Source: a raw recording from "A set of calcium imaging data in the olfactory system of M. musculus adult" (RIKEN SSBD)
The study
In vivo two-photon GCaMP imaging of sensory neurons, their axon terminals in glomeruli, and mitral/tufted cells, comparing activity during nasal airflow (natural breathing, artificial sniffing or continuous flow) and during odors at several dilutions.

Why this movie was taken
It is one of many recordings, a narrow strip scanned fast (about 28 Hz) to follow single sniff cycles. The mouse is alive and tracheotomized, with artificial sniffing (one cycle per 0.6 s, inferred). GCaMP3 reports calcium in mitral/tufted cells of the olfactory bulb (dendrites in glomeruli, inferred). Odor: acetophenone 1:100 (inferred from the label) for 12 s; onset about 55 s is inferred, not recorded, so the end would be about 67 s. Both panels show the same 509 x 24 µm strip. Top: fluorescence (gray). Bottom: dF/F against the 48-53 s mean; black no change, red +30%, yellow +80%, white +150% or more, blue -25%, cyan -50%. 264 frames, 0.106 s apart, each the mean of 3 scans, cover 48.0-75.9 s of 81 s. Blurred; no motion or bleaching correction; no breathing trace.

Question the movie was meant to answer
Does fluorescence along the strip change around the odor exposure or with the sniff cycle, and if so where, when and in which direction?

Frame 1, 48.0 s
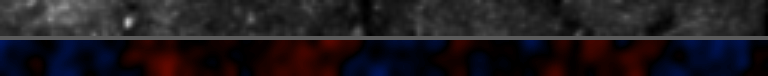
Mitral and tufted cells, the output neurons of the olfactory bulb, are idling here before odor, with calcium only slightly above or below their own resting average. Each normally sends an apical dendritic tuft into one glomerulus, where axons of sensory neurons sharing one odorant receptor release glutamate onto it. Depolarization and spiking admit calcium, which GCaMP3 reports with a lag, while periglomerular and granule cell inhibition can push activity below rest. Nasal airflow alone can drive this circuit, partly because sensory neurons respond to mechanical stimulation, so artificial sniffs every 0.6 s may impose a rhythm before acetophenone adds chemical drive.

The strip is narrower than a typical mouse glomerulus (roughly 50-100 µm) but long enough to cross several, probably sampling a slice of each. The resting fluorescence is grainy, as expected of intermingled dendrites; the one compact bright spot is perhaps a strongly labelled process or small cell, and the dark gaps are perhaps vessels or unlabelled tissue. Weak rises occupy patches tens of micrometres wide, alternating with weak dips. That scale would suit neighbouring glomeruli at different sniff phases, but noise or slight tissue movement could produce the same pattern, and one frame cannot show a rhythm.

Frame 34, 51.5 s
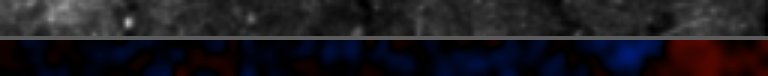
The mitral and tufted cells are still in their pre-odor state, with no sustained rise or fall along the strip, but their calcium is not wandering at random. Averaged over whole stretches, the tissue up to the compact bright spot, the stretch from there to the middle dark gap and the one between the middle and last gaps each swing by about ±1-2.5% every 0.6 s. The stretch past the bright spot runs opposite to the tissue before it. Mitral and tufted cells elsewhere also follow airflow without odor [PMC7378796], so the artificial sniffs are probably driving neighbouring glomeruli at different phases. The bright spot shifts by about 0.2 µm at the same rate, so slight tissue movement could contribute to so small a signal.

The dendrites at the end of the strip beyond the last dark gap behave differently: they dip together, rise near 49.7 s, dip again, and are up at 51.5 s while the tissue just across the gap is down. Shared changes suit tufts in one glomerulus, driven by common input and coupled to each other. Their waves are slower than the sniff cycle, so spontaneous activity or slight focus shifts beside a possible vessel could explain them equally well.

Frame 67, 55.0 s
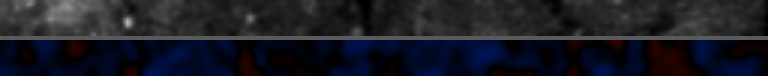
The mitral and tufted cells reach the inferred odor onset without a clear response: calcium along the strip still stays within a few percent of rest. That says little about acetophenone yet, because odor delivery, sensory transduction, synaptic drive and GCaMP3's slow rise all add delay.

The faint sniff-rate rhythm continues at about ±1-1.5% in the stretches up to the last gap, again with the tissue just past the bright spot opposite to the tissue before it. A stable relation over several seconds suits airflow reaching different glomeruli at different phases, although slight movement with each sniff remains possible.

The dendrites flanking the last dark gap show no such order. They oppose each other at 51.5 s and, more faintly and reversed, at 53.3 s, but both are up at 53.8 s and the rise has largely gone by 54.4 s. Independent spontaneous input could do this, as could small focus shifts.

Much of the middle of the strip sits about 2-3% below its reference from 53.8 s onward. Because this begins before the inferred odor, it should not be read as odor-evoked inhibition; slow drift in activity, bleaching or focus is more likely.

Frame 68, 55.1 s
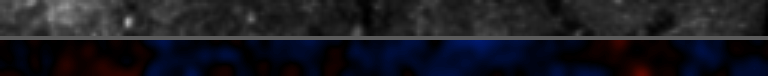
The mitral and tufted cells show no recognisable odor response in this 0.1 s step; the weak rises and dips are simply redistributed. Tissue around the compact bright spot moves slightly above its reference, while much of the middle stays slightly below, continuing the dip that began before the inferred odor onset. Next to the last dark gap, the small rise shifts to the dendrites just before the gap, and the tissue beyond remains weakly down.

The speed of these changes is informative. GCaMP3 usually takes several hundred milliseconds to lose its signal after calcium falls, so a patch that fades within 0.1 s is more likely noise or slight movement than mitral/tufted cells switching off. Any acetophenone drive would probably still be passing through odor delivery, transduction and synaptic delay. A real response should hold its place over successive frames, or return with successive sniffs.

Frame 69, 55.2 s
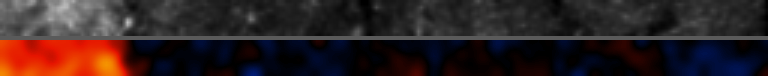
The mitral and tufted cell dendrites at the end of the strip holding the compact bright spot now fire up together, the first clear response here. From near rest at 55.1 s, GCaMP3 fluorescence jumps roughly 30-45% within one 0.1 s step, filling about 80 µm and stopping sharply near the bright spot. That width and edge suit one glomerulus, whose tufts share receptor-specific input and excite one another through gap junctions and glutamate spillover, which is probably why they rise nearly as one. The landmarks stay put and the rest of the strip remains near baseline, so movement is an unlikely cause. The jump is also some twenty times the faint sniff-rate swing seen before.

The timing fits acetophenone arriving on a sniff, though the onset is inferred and a spontaneous or airflow-driven burst is not excluded. The weak rise near the bright spot at 55.1 s may have been its first sign. Neighbouring dendrites show no clear inhibition; the earlier mid-strip dip has actually eased.

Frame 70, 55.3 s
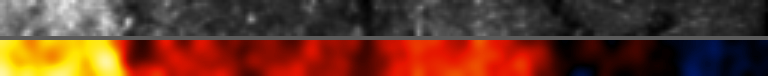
A second group of mitral/tufted cells now joins the response, about one 0.1 s step after the first. In the stretch between the middle and last dark gaps, roughly 110 µm long, dendrites go from rest to about +25-40%, while the first glomerulus climbs on to roughly +65-105%. Tissue between the two starts to rise in the same step but reaches less, about 15-25%. The second group is stronger despite lying farther away, so scattered light from the first glomerulus cannot explain it; it is probably another glomerulus, or more than one, with its own sensory input.

The delay could reflect sensory neurons with lower acetophenone sensitivity reaching threshold later, or slower synaptic recruitment. The weaker middle may mix modest local activity with out-of-focus dendrites.

Beyond the last dark gap, cells remain near rest. The slight dip at the far end was already present, so it is not new inhibition. This selectivity, with landmarks in place, argues against movement and strengthens the odor reading, though an airflow-driven response remains possible.

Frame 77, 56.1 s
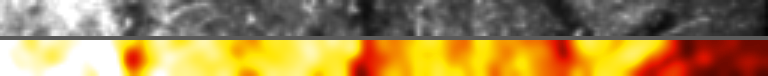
Mitral/tufted cells along most of the strip are now recruited, group by group. The dendrites between the first glomerulus and the middle gap surge at 55.4-55.5 s to roughly +65-110%, overtaking the second group and making curved processes visible. Their abrupt edge at the middle gap marks them as probably one or more separate glomeruli whose response peaks later. Next, the wedge between the last gap and a further oblique one climbs from rest to about +80% by 55.9 s. Cells beyond change from a slight dip to weak elevation, nearly +20%, possibly scattered light.

The second group sags after about 55.5 s and rebounds at 56.0 s to roughly +60-80%. That 0.6 s between rises matches the inferred sniff cycle and suits renewed drive from the next sniff, with inhibition perhaps shaping the sag, but one repeat cannot prove locking. The first glomerulus dips slightly with it at 55.7 s. The dendrites between them do the reverse, peaking near +120% at 55.7 s and easing to about +105% as the second group peaks, so their drive may arrive at a later sniff phase. The wedge levels off. Such broad, lasting recruitment strengthens the acetophenone interpretation.

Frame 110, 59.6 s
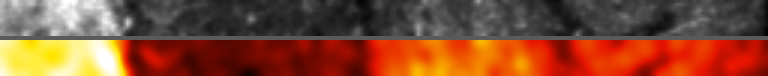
The mitral/tufted cells now follow the sniffs clearly, but at two phases, and one large territory loses most of its response while the inferred odor continues. The second group rises and falls every 0.6 s, from about +70% down to +35-40% early on and from about +50% to +25% by 59.4 s. The first glomerulus cycles in step from a higher floor, its troughs sinking from about +120% to +90%. Each sniff probably renews their receptor input.

Dendrites between the first glomerulus and the middle gap fall from about +105-120% to roughly +15%. They fall in steps, with a hump each cycle that peaks about 0.3 s after the second group's. Neither movement in one direction nor scattered light from neighbours readily explains opposite timing in equally bright tissue. The decline takes some 3 s, longer than GCaMP3 decay alone should need, so their drive wanes. In other mouse recordings, glomerular responses weakened after long odor exposure mainly through sensory-neuron adaptation [PMC4585128]; inhibition could also contribute.

The wedge falls to about +35% by 57.4 s, recovers to +55% at 58.3 s, then falls again, suggesting uneven drive. Cells beyond it climb to about +30-55% as the wedge weakens. They peak when the second group is low, so they are probably active themselves rather than lit by it.

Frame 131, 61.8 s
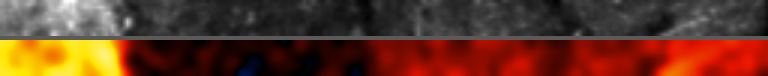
The first glomerulus and the second group of mitral/tufted cells keep following the sniffs together. Their calcium dips at about 60.0, 60.6, 61.2 and 61.8 s and peaks between, the second group swinging between roughly +20-25% and +45-50%. Each sniff probably renews receptor input, although no breathing trace confirms it. The same stretch swung by only about 2% per cycle before odor, so any movement made by the sniffs themselves is unlikely to supply most of this rhythm.

The oblique process at the far end does the opposite: it brightens at every dip, its lower end moving between about +35% and +65%. Dendrites firing half a cycle later would do this, and a rhythmic focus shift could exaggerate it.

Cells between the first glomerulus and the middle gap lose the last of their response, from about +15% to +5%, still with faint humps at the others' dips; small shifting patches below rest are too weak to establish inhibition. The wedge falls from about +40% to +10% by 61.3 s, then partly recovers, while cells beyond stay active, strengthening my reading that they have their own input. Drive or adaptation thus probably differs between glomeruli while odor presumably continues.

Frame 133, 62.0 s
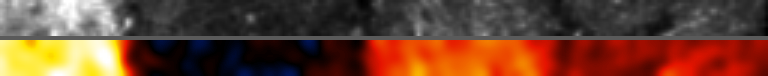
The second group of mitral/tufted cells is recruited again, probably by the next sniff's pulse of receptor input. Its calcium climbs from about +15-25% to +30-40% at 61.9 s and +40-60% at 62.0 s, across nearly the whole stretch between the middle and last gaps. Its upright process brightens in place with its surroundings. This fast, shared rise suits a synchronous volley amplified by coupling between tufts. The first glomerulus rises too, from roughly +80-100% to +90-140%, so the two again move together, probably through common sniff timing.

Cells between them gain nothing and show more weak dips, perhaps from lateral inhibition, though the patches are too small and changeable to establish it. The far oblique process fades from about +45% to +30% as the others rise, repeating the opposite relation. Rhythmic focus shift could still contribute, but a rise confined between two gaps, with landmarks steady, favours neural drive.

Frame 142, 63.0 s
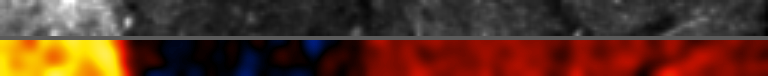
The first glomerulus and the second group of mitral/tufted cells complete another shared cycle, making sniff-paced drive more convincing. The second group falls from about +40-50% at 62.0 s to +20-25% by 62.3-62.4 s, returns to about +40% at 62.6 s and sinks to +15-20% by 63.0 s. With the 61.8 s dip, this matches a 0.6 s cycle. The first glomerulus follows from a higher floor, staying above about +60%, perhaps because denser firing leaves less time for calcium to clear.

Halving within 0.3 s needs no artifact: GCaMP3 in cortical dendrites lost half its signal in about 0.19 s after a spike train [PMC3465963], so calcium entry may nearly stop between sniffs. The same small spots weaken in the first glomerulus at each trough, which could reflect fixed structure or a small focus shift added to the neural rhythm. The far oblique process brightens at 62.2-62.3 s but barely does at 63.0 s, so its opposite phase is less regular.

Between the two groups, cells stay near rest; a few weak dips now hold their places, compatible with mild inhibition but still unproven.

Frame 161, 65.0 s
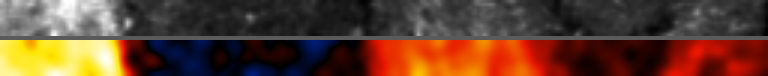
The first glomerulus and the second group of mitral/tufted cells keep cycling together, with little sign of fatigue late in the inferred odor period. The second group completes three full cycles, peaking at about +35-40% near 63.2, 63.8 and 64.4 s and falling to about +15% near 63.6, 64.1 and 64.8 s, then reaches about +40% at 65.0 s. That is continued 0.6 s sniff drive, with receptor input still sufficient to renew each volley. The first glomerulus repeats its shallower cycle, and the same spots weaken at its troughs, so focus shift may still add a little to the rhythm.

The wedge does not follow: it rises to about +20% at 64.3 s, then sinks almost to rest at 65.0 s while the second group peaks. Different sniff phase, inhibition or irregular input could explain this. Cells beyond fade to about +15% near 64.7 s and begin to brighten at 65.0 s, without a clear cycle of their own.

Between the two main groups, calcium averages only about 2-3% below rest, with patches near -5%. These dips persist through peaks and troughs, suggesting tonic inhibition, slow bleaching or baseline drift rather than sniff-timed suppression.

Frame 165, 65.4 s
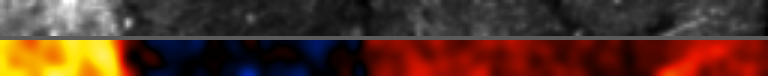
The second group of mitral/tufted cells goes quiet between volleys, as expected if receptor input pauses after each sniff. Its calcium eases from about +40% at 65.0 s, falls fastest after 65.1 s and reaches +15-20% by 65.4 s. The smooth fall across the whole stretch suggests that shared drive stops while GCaMP3 signal decays, perhaps hastened by periglomerular inhibition. The first glomerulus sinks only to about +60-95%, its usual high floor, and the same internal spots weaken most.

Meanwhile the far oblique process emerges, from barely distinct at 65.0 s to a crisp line by 65.2-65.3 s, with its lower end near +45%, and starts to fade by 65.4 s. A dendrite firing later in the sniff cycle would do this. Such sharpening could also come from a small focus shift, though a shift confined to the far end would not empty the second group.

The wedge barely follows, and weak dips persist between the two main groups, so neither shows clear sniff timing here.

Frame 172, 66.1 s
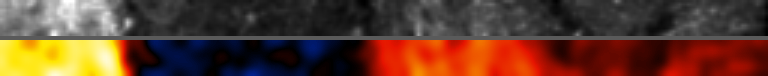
The first glomerulus and the second group of mitral/tufted cells go through another full shared volley and start the next, so sniff-paced drive persists close to the inferred odor end. The second group climbs from about +15-20% at 65.4 s to +35-40% at 65.6 s, drains to about +15% by 65.9-66.0 s, then jumps back to +35-40% by 66.1 s. A rise faster than the fall suits a synchronous burst of calcium entry followed by slower clearance and GCaMP3 decay. The first glomerulus keeps the same timing from its higher floor.

The far oblique process stays sharp through the 65.6 s peak, brightens slightly to 65.7-65.8 s and fades from 65.9 s, before the second group rises. Here it lags the second group rather than opposing it, so its phase varies between cycles. A single focus shift thus explains the shared rhythm less well, though movement may still contribute.

The wedge rises to about +15-20% at 65.8-65.9 s, as the second group falls, and sinks by 66.0 s. The change is several times its pre-odor fluctuation, so it probably reflects later, weaker drive. Weak dips between the main groups persist without clear sniff timing.

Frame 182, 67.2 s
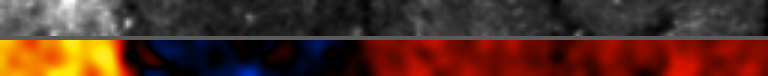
The first glomerulus and the second group of mitral/tufted cells give two more strong shared volleys around the inferred odor end, then fall into a trough that does not yet show odor loss. The second group reaches about +45% at 66.2 s, drains to +15-20% at 66.6 s, returns to about +45% at 66.9 s, then drops to +15-20% by 67.2 s, matching earlier troughs. The first glomerulus follows, from roughly +80-125% at 66.9 s to +50-80%. Airway clearance, transduction and GCaMP3 decay would delay any offset, so the next sniff is the test.

The wedge again runs late: it reaches about +20% at 66.5 s, sinks nearly to rest by the 66.9 s peak, and rises to about +15% by 67.2 s. Weaker receptor input or early inhibition could delay its cells' firing, though its cycles are small and irregular. Cells beyond and the neighbouring oblique process also fall nearly to rest at 66.8-66.9 s and brighten from 67.0 s, so later-phase drive may extend across this end of the strip; focus shift remains possible. Weak dips between the main groups persist.

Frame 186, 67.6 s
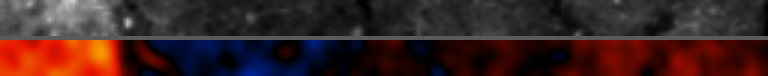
The second group of mitral/tufted cells misses its expected volley, the first sign that acetophenone drive is failing. A 0.6 s cycle after the 66.9 s peak predicts renewal near 67.5 s, yet calcium holds around +15-20% through 67.3 s, then falls to near rest by 67.6 s, below its earlier troughs. If sniffing continues, air without odor probably no longer excites its receptor input enough, so calcium clears and GCaMP3 signal decays without renewal. A late or weak sniff remains possible.

The first glomerulus misses the same volley, declining without rebound from about +50-80% to +30-50%; its larger calcium load probably takes longer to clear.

Cells in the wedge and beyond still peak late, at about +20% near 67.3-67.4 s, before easing to about +10%. This supports a delayed response to the last volley. With landmarks steady, focus shift explains the shared fall poorly. Dips between the main groups broaden slightly, perhaps reflecting lingering inhibition or less scattered light from falling neighbours.

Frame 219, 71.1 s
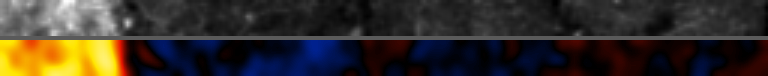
The first glomerulus's mitral/tufted cells resume sniff-paced firing after one missed volley, so odor drive has not failed everywhere. Their calcium falls on to about +30% at 67.8 s, jumps to +75% at 68.0 s, and then cycles every 0.6 s between about +50% and +85% through 71.1 s. These peaks fall close to where the earlier rhythm would have put them two cycles after the last volley, so one sniff probably failed to excite the glomerulus and later ones succeeded. Residual acetophenone on their most sensitive receptors could do this; a brief change in airflow or in inhibition at odor switching could explain the gap. Steady persistent firing would not produce the cycles. Airflow alone is less likely, because its pre-odor swing was only about 2%.

The second group does lose its odor drive, settling about 2-5% below rest from 67.8 s. A swing of only about ±1.5% at the sniff rate remains, like that before odor. Mild inhibition or slow bleaching could explain this level, and the similar dips between the two groups. Cells beyond the wedge fade toward rest, while the wedge fluctuates slowly, reaching about +20% at 70.5 s before nearing rest at 71.1 s.

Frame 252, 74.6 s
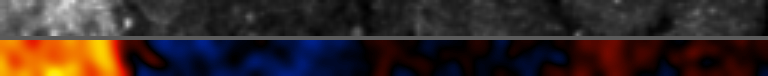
The first glomerulus's mitral/tufted cells slowly wind down, some 4-8 s after the inferred odor end, while still firing with each sniff. Their calcium cycles every 0.6 s; the peaks shrink from about +80% at 71.7 s to +50-55% at 74.1-74.6 s and the troughs from about +45% to +30%. Unrenewed GCaMP3 signal should clear much faster, so each sniff probably brings a waning drive, most simply residual acetophenone on sensitive receptors. Slow firing among coupled tufts might raise the floor. The same internal spots stay weakest and the edge stays sharp, so focus drift is unlikely.

The wedge remains intermittently active, at about +10% around 71.8-72.3 s, near rest at 72.8-73.1 s, about +20% at 74.0 s and +10% at 74.6 s. Cells beyond are weakly raised but not strictly in step. These waves are slower than the sniff cycle, so weak residual odor or spontaneous input is likelier than one volley per sniff.

The second group stays a few percent below rest. Dips next to the first glomerulus persist while it declines, favouring slow bleaching or baseline drift over inhibition linked to its activity.

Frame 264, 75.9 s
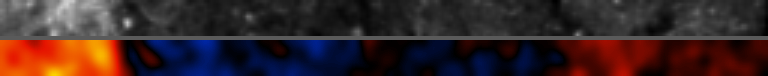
The first glomerulus's mitral/tufted cells are still sniff-paced as their response winds down. Their calcium drops from about +55% at 74.7 s to +30% at 75.1 s, returns to +45% by 75.3 s, sinks to +25% by 75.6 s and is back at +45% at 75.9 s. Peaks and troughs keep the 0.6 s spacing, so each sniff probably still carries enough residual acetophenone to excite sensitive receptors. The troughs stay above rest, so slow clearance or some continuing firing fills the gaps. Falls this fast are within GCaMP3's known decay, half in about 0.19 s in cortical dendrites [PMC3465963], so they need no focus shift, though a small one could add.

The wedge is weak at 75.1 s and reaches about +15% at 75.9 s. Cells beyond rise from near rest to about +10-15% at 75.4-75.5 s, just after the first glomerulus's rebound, suggesting weak, later drive, though one cycle proves little.

The second group stays slightly below rest without clear volleys, so the lingering drive remains selective between glomeruli.

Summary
Mitral and tufted cells send dendritic tufts into glomeruli, where sensory axons sharing one receptor excite them; local inhibition and coupling between tufts shape the output that GCaMP3 reports. From 48.0 to 55.1 s, calcium stayed near rest, with a faint ±1-2% swing at the 0.6 s sniff rate. At 55.2 s, dendrites in one probable glomerulus, ending sharply near the compact bright spot, fired together. A second group between two dark gaps joined at 55.3 s, the territory between them surged by 55.5 s, the wedge past the last gap followed by 55.9 s, and cells beyond rose later. From the first sniffs of the response, the first glomerulus and second group rose and fell together every 0.6 s, while the territory between them peaked about 0.3 s later in each cycle and fell nearly to rest by about 61 s. Both main groups missed a volley at about 67.5 s. The second group then settled slightly below rest; the first glomerulus resumed its cycles at 68.0 s and waned slowly, still peaking near +45% at 75.9 s.

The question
Largely answered. Calcium rises around the inferred odor onset, selectively and in sequence: 48.0 s shows rest and 55.3 s the first glomerulus and second group active. At 62.0 s both are high while the cells between them are at rest; at 67.2 s both are in a trough. By 75.9 s strong activity remains only in the first glomerulus. The sniff rhythm runs through the odor and, in the first glomerulus, beyond it; before odor it is only about 2%, so movement by the sniffs is unlikely to explain most of the larger swings. Without a breathing trace, the phase within a sniff is unknown. Decreases of a few percent could be inhibition, bleaching or drift. Three other trials of the same field repeat the sequence. The second group responds for about 12 s in each, even when its onset comes up to a second later, which strongly supports an odor response; an odorless control and recorded valve times are still missing.

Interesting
1. Neighbouring territories adapt differently. The cells between the two main groups lost most of their response within about 4 s while their neighbours continued, in every trial. Receptor adaptation or local inhibition could do this. The difference is clear, its cause unknown. Image sensory axon terminals and mitral/tufted dendrites in the same glomeruli, then block presynaptic GABA-B receptors.

2. The first glomerulus skipped one sniff at odor end, then kept cycling for more than 8 s, while the second group stopped; all four trials did this. High-affinity receptors may detect residual odor, and airflow or inhibition may change briefly at switching. I am confident of the pattern, less so why. Measure odor with a photoionization detector, record airflow, vary concentration, and pause sniffing after odor: lost rhythm would implicate nasal input.

3. Adjacent territories use opposite sniff phases. The cells between the main groups peak about half a cycle from the first glomerulus during odor, and weakly so even before it, in all four trials; cells at the far end also run late early in the odor. Different airflow-driven phases, inhibition or slower receptor input could set this. The phase difference during odor is clear; the pre-odor one is small and could include movement. Average trials against recorded airflow, with motion correction and a calcium-insensitive reference dye, and vary sniff rate.

